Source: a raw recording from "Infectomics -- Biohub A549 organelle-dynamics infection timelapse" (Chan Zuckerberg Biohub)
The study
Live A549 human lung adenocarcinoma cells carrying fluorescent reporters were filmed over time on Mantis, a correlative label-free and light-sheet microscope, to build a collection on organelle dynamics during infection. With this marker the archive holds Zika virus fields (MOI 5, 30 fields in five wells) and uninfected controls (6 fields, one well).

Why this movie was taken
It is one Zika virus field (MOI 5, well A4) of that collection, not chosen for what it shows; it may be uneventful. Left panel: fluorescence, green = TOMM20 (mitochondria), magenta = pAL17 (viral infection reporter). From general knowledge, not the record, such sensors are anchored in the endoplasmic reticulum and move into the nucleus once cut by the viral protease. Right panel: label-free phase of the same field, one plane. 61 frames, 30 min apart, 5 h to 35 h after infection (archive's 'hours post perturbation' taken as the first frame); 0.227 µm per pixel. Fluorescence is a projection that may not span the cells' depth, at fixed contrast with gamma 0.7; the brightest parts can saturate. Bleaching, drift and focus are uncorrected. Fields of one well can overlap.

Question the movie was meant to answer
Do the mitochondria, the infection reporter's distribution and the cells' shape change over this period, and if so, when and in which cells?

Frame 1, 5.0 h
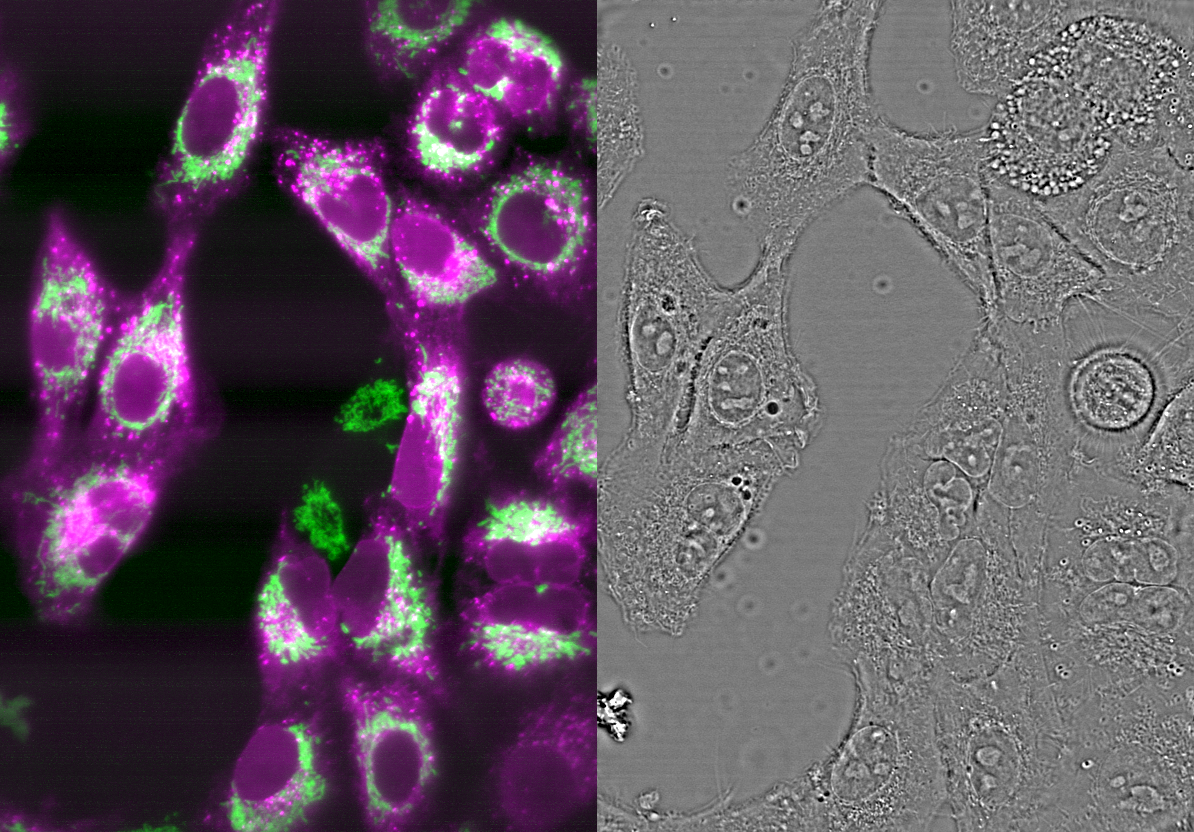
These A549 lung epithelial cells carry two reporters. TOMM20, part of the outer-membrane import complex, outlines the mitochondria, and pAL17 is meant to report infection. Zika virus translates its polyprotein and copies its RNA on remodelled ER membrane. If pAL17 works like similar sensors, viral NS2B-NS3 protease would cut it from its ER anchor and let it enter the nucleus. The movie asks whether that shift occurs, and whether mitochondria and cell shape change with it.

At 5 h most cells look healthy: spread, joined by thin extensions, with smooth oval nuclei and distinct nucleoli in phase. Their mitochondria form threads and short rods packed around the nucleus, often toward one side. pAL17 lies mainly in the cytoplasm and bright puncta, with a weaker signal over many nuclei. Viral protease is usually scarce this early, so this is probably baseline signal, leak or out-of-plane cytoplasm, and only a later rise relative to the cytoplasm would be informative. Two cells beside the central gap show TOMM20 but almost no pAL17, so they cannot report infection.

The population also varies for other reasons. Two adjoining cells have mirror-image mitochondria, as sisters can, but neighbours with opposed polarity would look the same. One rounded cell may be in mitosis, and a neighbouring pair is crowded with refractile vesicles, suggesting stress. None of this can yet be attributed to virus.

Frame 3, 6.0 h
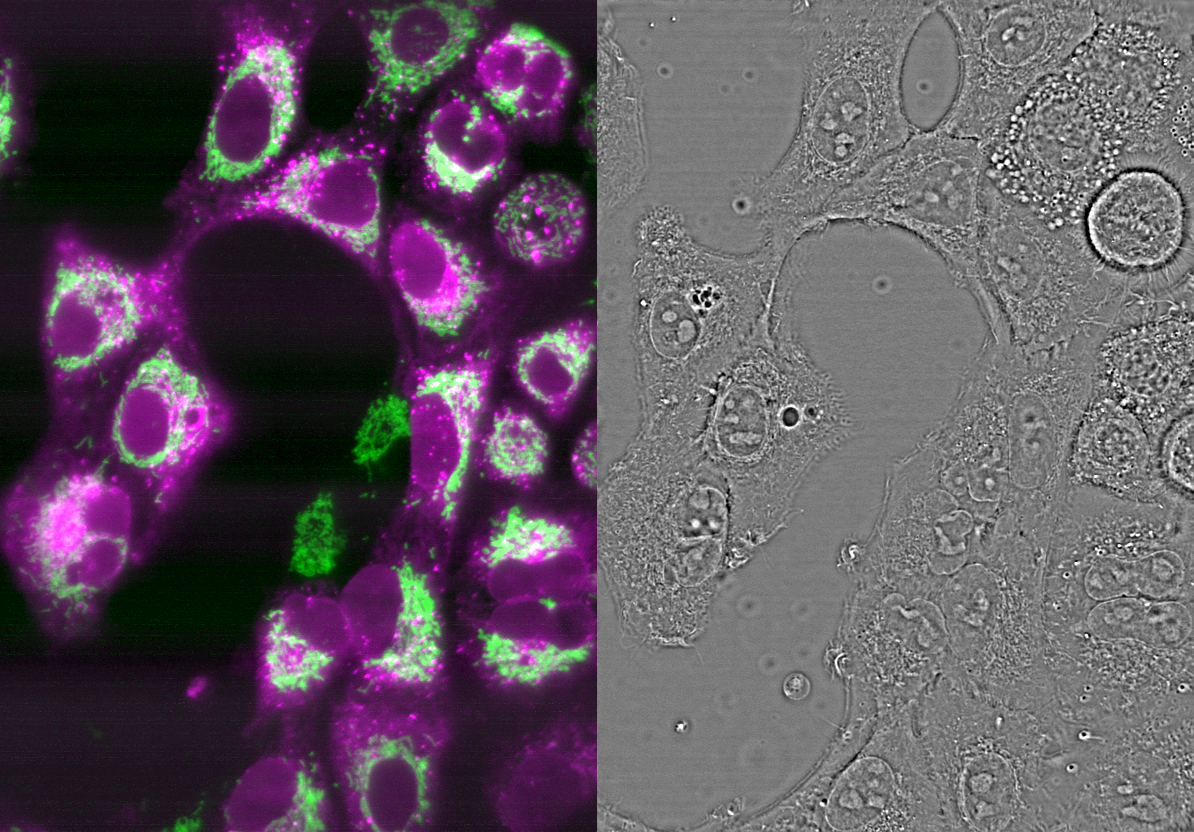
The epithelium is still cycling and migrating, with no clear infection response. The spread cell below the vesicle-filled pair kept a ring of mitochondria around a clear nucleus at 5.5 h, but by 6.0 h it has rounded up. Its mitochondria are scattered throughout and its nuclear outline is lost, as expected on entering mitosis, when nuclear envelope breakdown mixes nuclear and cytoplasmic pAL17.

The rounded cell noted at 5 h probably was mitotic: by 5.5 h two smaller cells flank its position, and mitochondria now ring the upper one's nucleus, although a neighbour moving in is possible. That nucleus already contains pAL17, suggesting that a soluble pool is imported as the envelope re-forms, without new cleavage.

Around the gap, the bordering cells have spread and drawn their margin into a smooth arc, probably actomyosin-supported migration. Elsewhere mitochondria remain threadlike and perinuclear, and nuclear pAL17 shows no convincing rise over cytoplasm.

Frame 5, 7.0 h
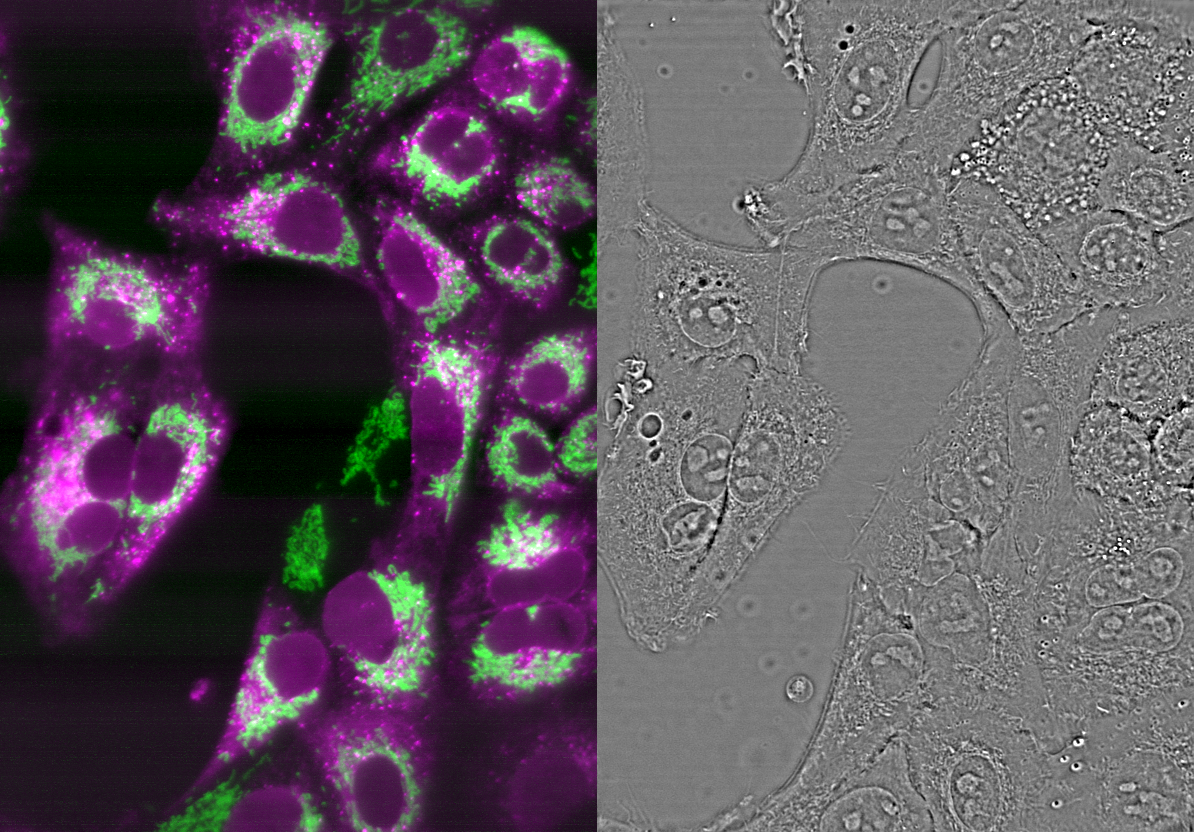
The rounded cell below the vesicle-filled pair has completed division, confirming that it was mitotic. By 6.5 h two smaller cells occupy its place, and by 7.0 h they have flattened, with nucleoli visible in phase. The lower daughter's mitochondria again ring a clear nucleus containing pAL17. This strengthens the case that nuclei import an existing soluble pool after division, so nuclear pAL17 alone is not evidence of viral cleavage.

Migration continues around the gap. One bordering cell extends a ruffled lamella into it at 6.5 h, probably actin-driven, but its nucleus moves the other way and abuts a neighbour's by 7.0 h. A cell on the lower margin elongates, its mitochondria extending into the tapering process, probably along microtubules. One pAL17-negative cell also sends branched mitochondrial threads outward, as expected of an intact, motile network.

No nucleus gains pAL17 convincingly over its cytoplasm, and mitochondria show no general fragmentation, so these shape changes fit division and motility better than infection.

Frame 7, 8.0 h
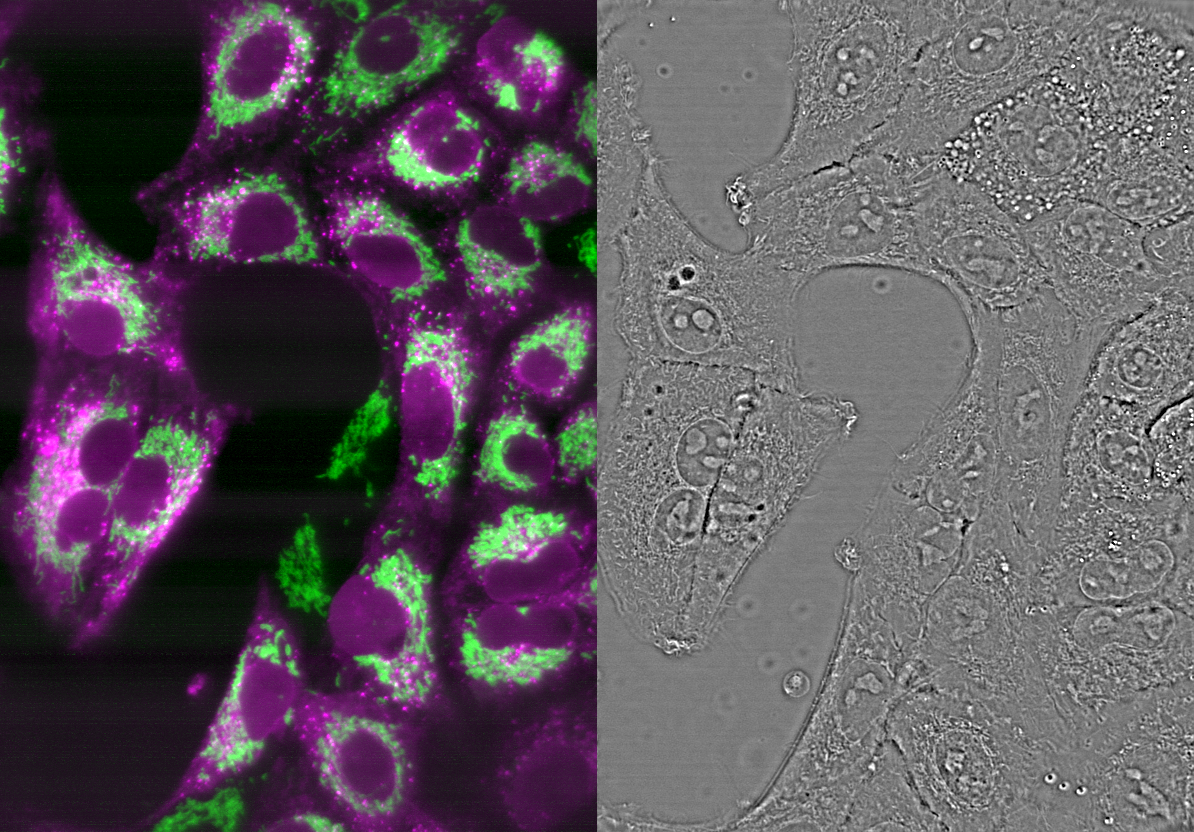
The epithelium is still dominated by post-mitotic spreading and migration, with no sign that viral protease has released more reporter. The daughter below the vesicle-filled pair breaks its ring of mitochondria: by 7.5 h some overlie the nucleus, and by 8.0 h they form a cap on one side. This probably reflects microtubules repolarising as the cell flattens in interphase, because the organelles remain threadlike.

At the gap, one of the left-hand cells pushes out a narrow process with a ruffled tip by 7.5 h, which persists at 8.0 h, consistent with actin-driven protrusion. The upper pAL17-negative cell draws in its branched mitochondrial threads by 7.5 h, then stretches the cluster again, so that extension was reversible.

In the upper vesicle-filled cell, mitochondria gather into a dense patch while refractile vesicles remain abundant. Stress is plausible, but rounding or overlap could compact them too. Across the field, nuclear pAL17 still shows no convincing gain over cytoplasm.

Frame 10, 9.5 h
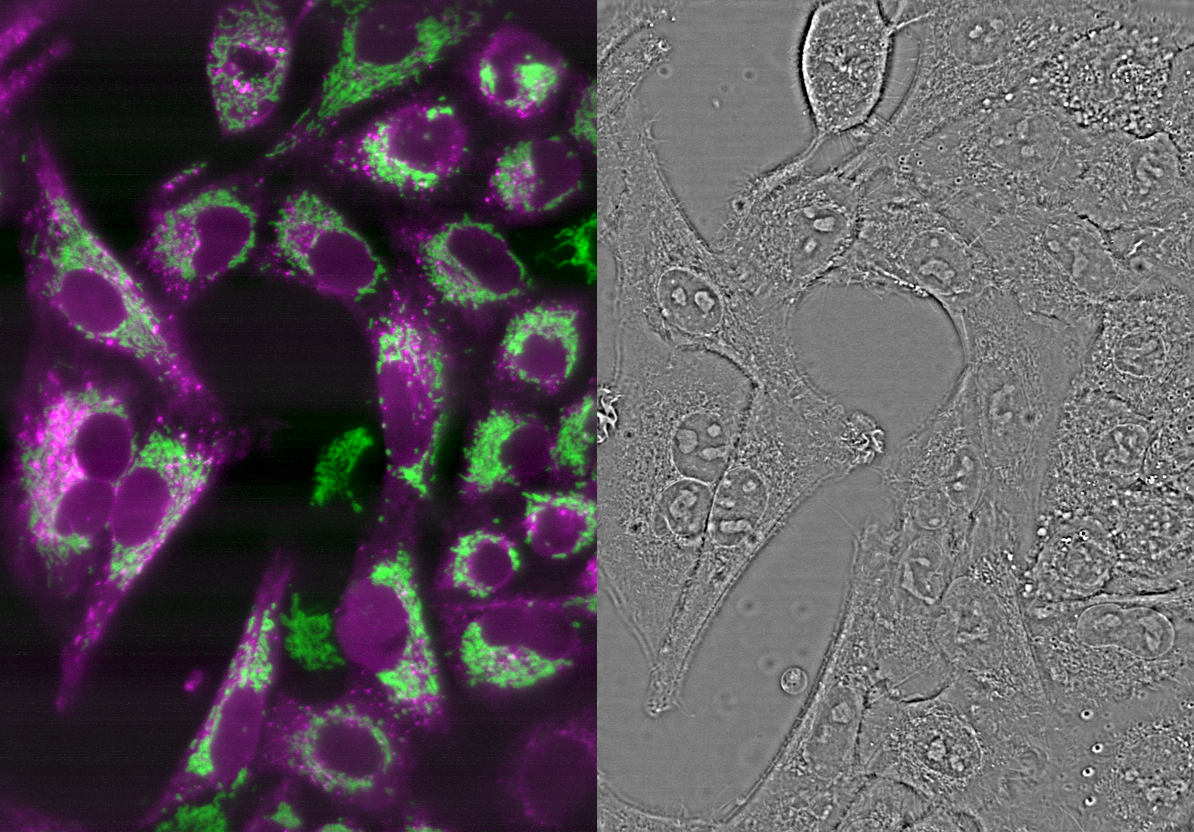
The population is still dividing at 9.5 h, with no convincing protease-like gain of pAL17 in nuclei. The upper cell of the stacked pair at the right rounds up at 9.0 h, scattering its mitochondria around a central zone that excludes both reporters, probably condensed chromosomes. By 9.5 h two small daughters have mitochondria ringing nuclei that already contain pAL17, but more weakly than the cytoplasm around them. Import of a small soluble pool, or simply cytoplasm above and below the nucleus, would explain that without cleavage.

The cell at the top of the gap, still spread at 9.0 h, is rounded by 9.5 h, with retraction fibres, dispersed mitochondria and nuclear pAL17 lost around a dark centre. It has probably entered mitosis, its cortex stiffening as adhesions release.

At the gap, left-hand cells lengthen into tapered processes, and one pushes a ruffled tip farther inward. The lower vesicle-filled cell shows far fewer refractile vesicles, weakening the case for progressive stress, though a focus change could hide some.

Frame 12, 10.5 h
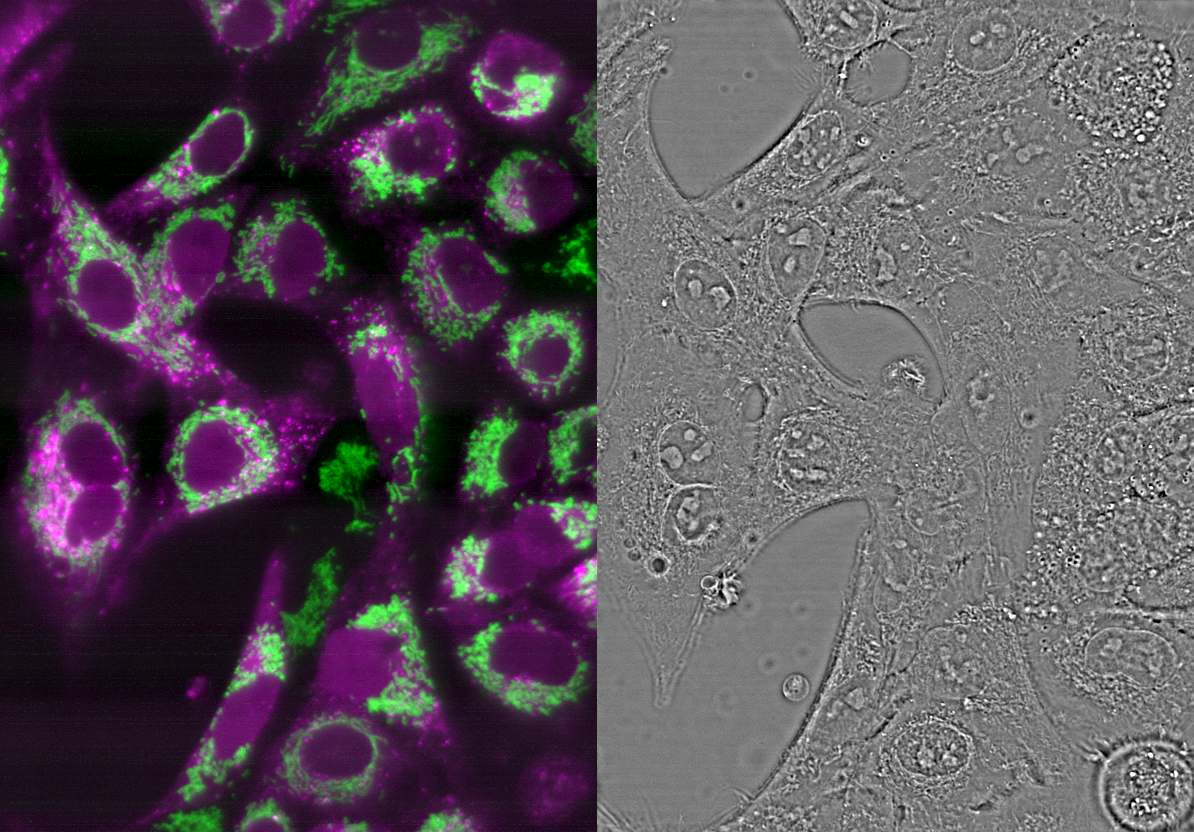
The gap-edge cells are closing the upper opening while the cell cycle continues, and pAL17 gives its first faint hint of a shift. In a few cells around the gaps, the nucleus now matches or slightly exceeds its cytoplasm, where it had been dimmer; right-hand cells keep darker nuclei. The change is too small to separate release from thinning cytoplasm.

The rounded cell above the gap was indeed mitotic: by 10.0 h two daughters remain joined by a thin bridge, probably late cytokinesis. By 10.5 h the lower daughter has flattened, with mitochondria around a nucleus that holds some pAL17.

A left-hand cell broadens its ruffled process into a lamella that narrows the upper gap. Its nucleus moves away from the adjacent nuclear pair, and its mitochondria leave the rear tail to ring it by 10.5 h, as when a migrating cell pulls in its rear or prepares for mitosis. The two nuclei left behind share one mitochondrial field, so that cell may be binucleate.

Near the lower right, another cell becomes granular by 10.0 h and fully rounds by 10.5 h. Mitosis is likely, but death is not excluded. The upper vesicle-filled cell also contracts, with mitochondria still compacted; elsewhere the networks remain threadlike.

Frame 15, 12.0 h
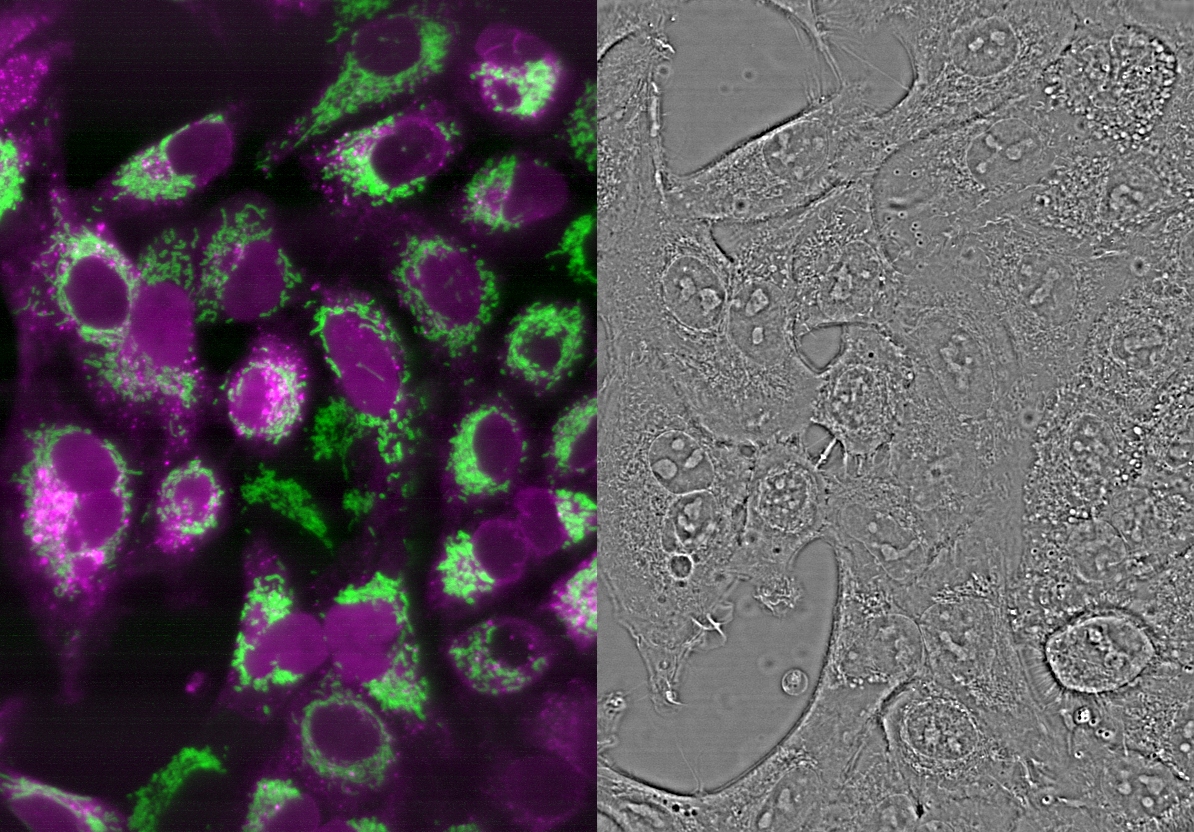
Viral protease has probably begun to free reporter in cells around the gaps. In the cell on the right edge of the upper gap, nuclear pAL17 overtakes the cytoplasm at 11.0 h and is about 1.5 times brighter by 12.0 h, without a division. Two touching cells at the lower gap and the left-hand paired nuclei brighten too. Their cytoplasm dims or stays level while the nuclei gain, as expected when cleaved reporter leaves the ER. A similar sensor in dengue infection starts entering nuclei about 8 h after infection [PMC9640912].

The cell bridging the two gaps draws in its edges by 11.0 h and loses nuclear pAL17 around a dark centre, as expected after envelope breakdown. By 11.5 h two rounded daughters inherit mitochondria and pAL17 puncta; by 12.0 h they have flattened, reducing the upper gap to small openings. Their nuclei are already at least as bright as their cytoplasm, unlike the right-hand daughters at 9.5 h, so some reporter was probably cleaved before division.

The rounded cell near the lower right becomes strongly blebbed at 11.0 h, then is replaced by flat cells with clear nucleoli, favouring division over death. Its neighbour rounds up at 12.0 h with mitochondria dispersing and a dark centre, probably another mitosis.

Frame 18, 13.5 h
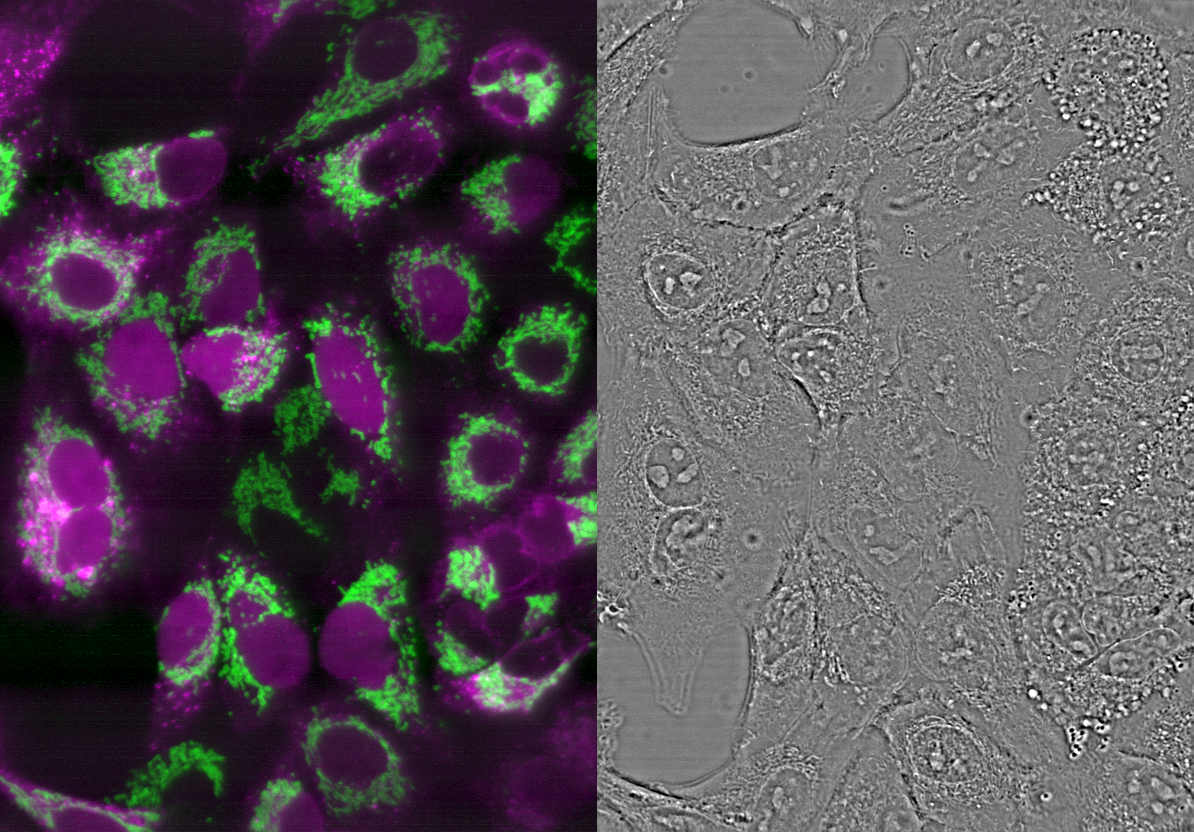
Nuclear entry of pAL17 now spreads through the centre and left of the field. By 13.5 h about ten nuclei stand out over their cytoplasm, including the right-edge cell, the left-hand pair, the bridging cell's daughters and the three cells meeting at the lower gap; in the strongest the nucleus is two to three times brighter. Most of these cells did not divide in between, and cytoplasmic puncta fade as nuclei hold or gain signal, so protease release is the best reading. Uninfected cells imaged alike keep nuclei no brighter than their cytoplasm at this time.

The monolayer keeps closing its gaps. The bridging cell's daughters part: the upper one flattens against its neighbours, while the lower elongates at 12.5 h and travels down the edge of the lower gap to join the nuclear pair there by 13.5 h.

The rounded cell near the lower right probably divided, since by 13.5 h two nuclei lie between separate mitochondrial groups, though an incoming neighbour confuses the tracing. That neighbour, rich in cytoplasmic pAL17, has a comparatively dark nucleus, so its reporter is probably mostly uncleaved. The upper vesicle-filled cell stays rounded. Mitochondria remain threadlike in filled and unfilled cells alike.

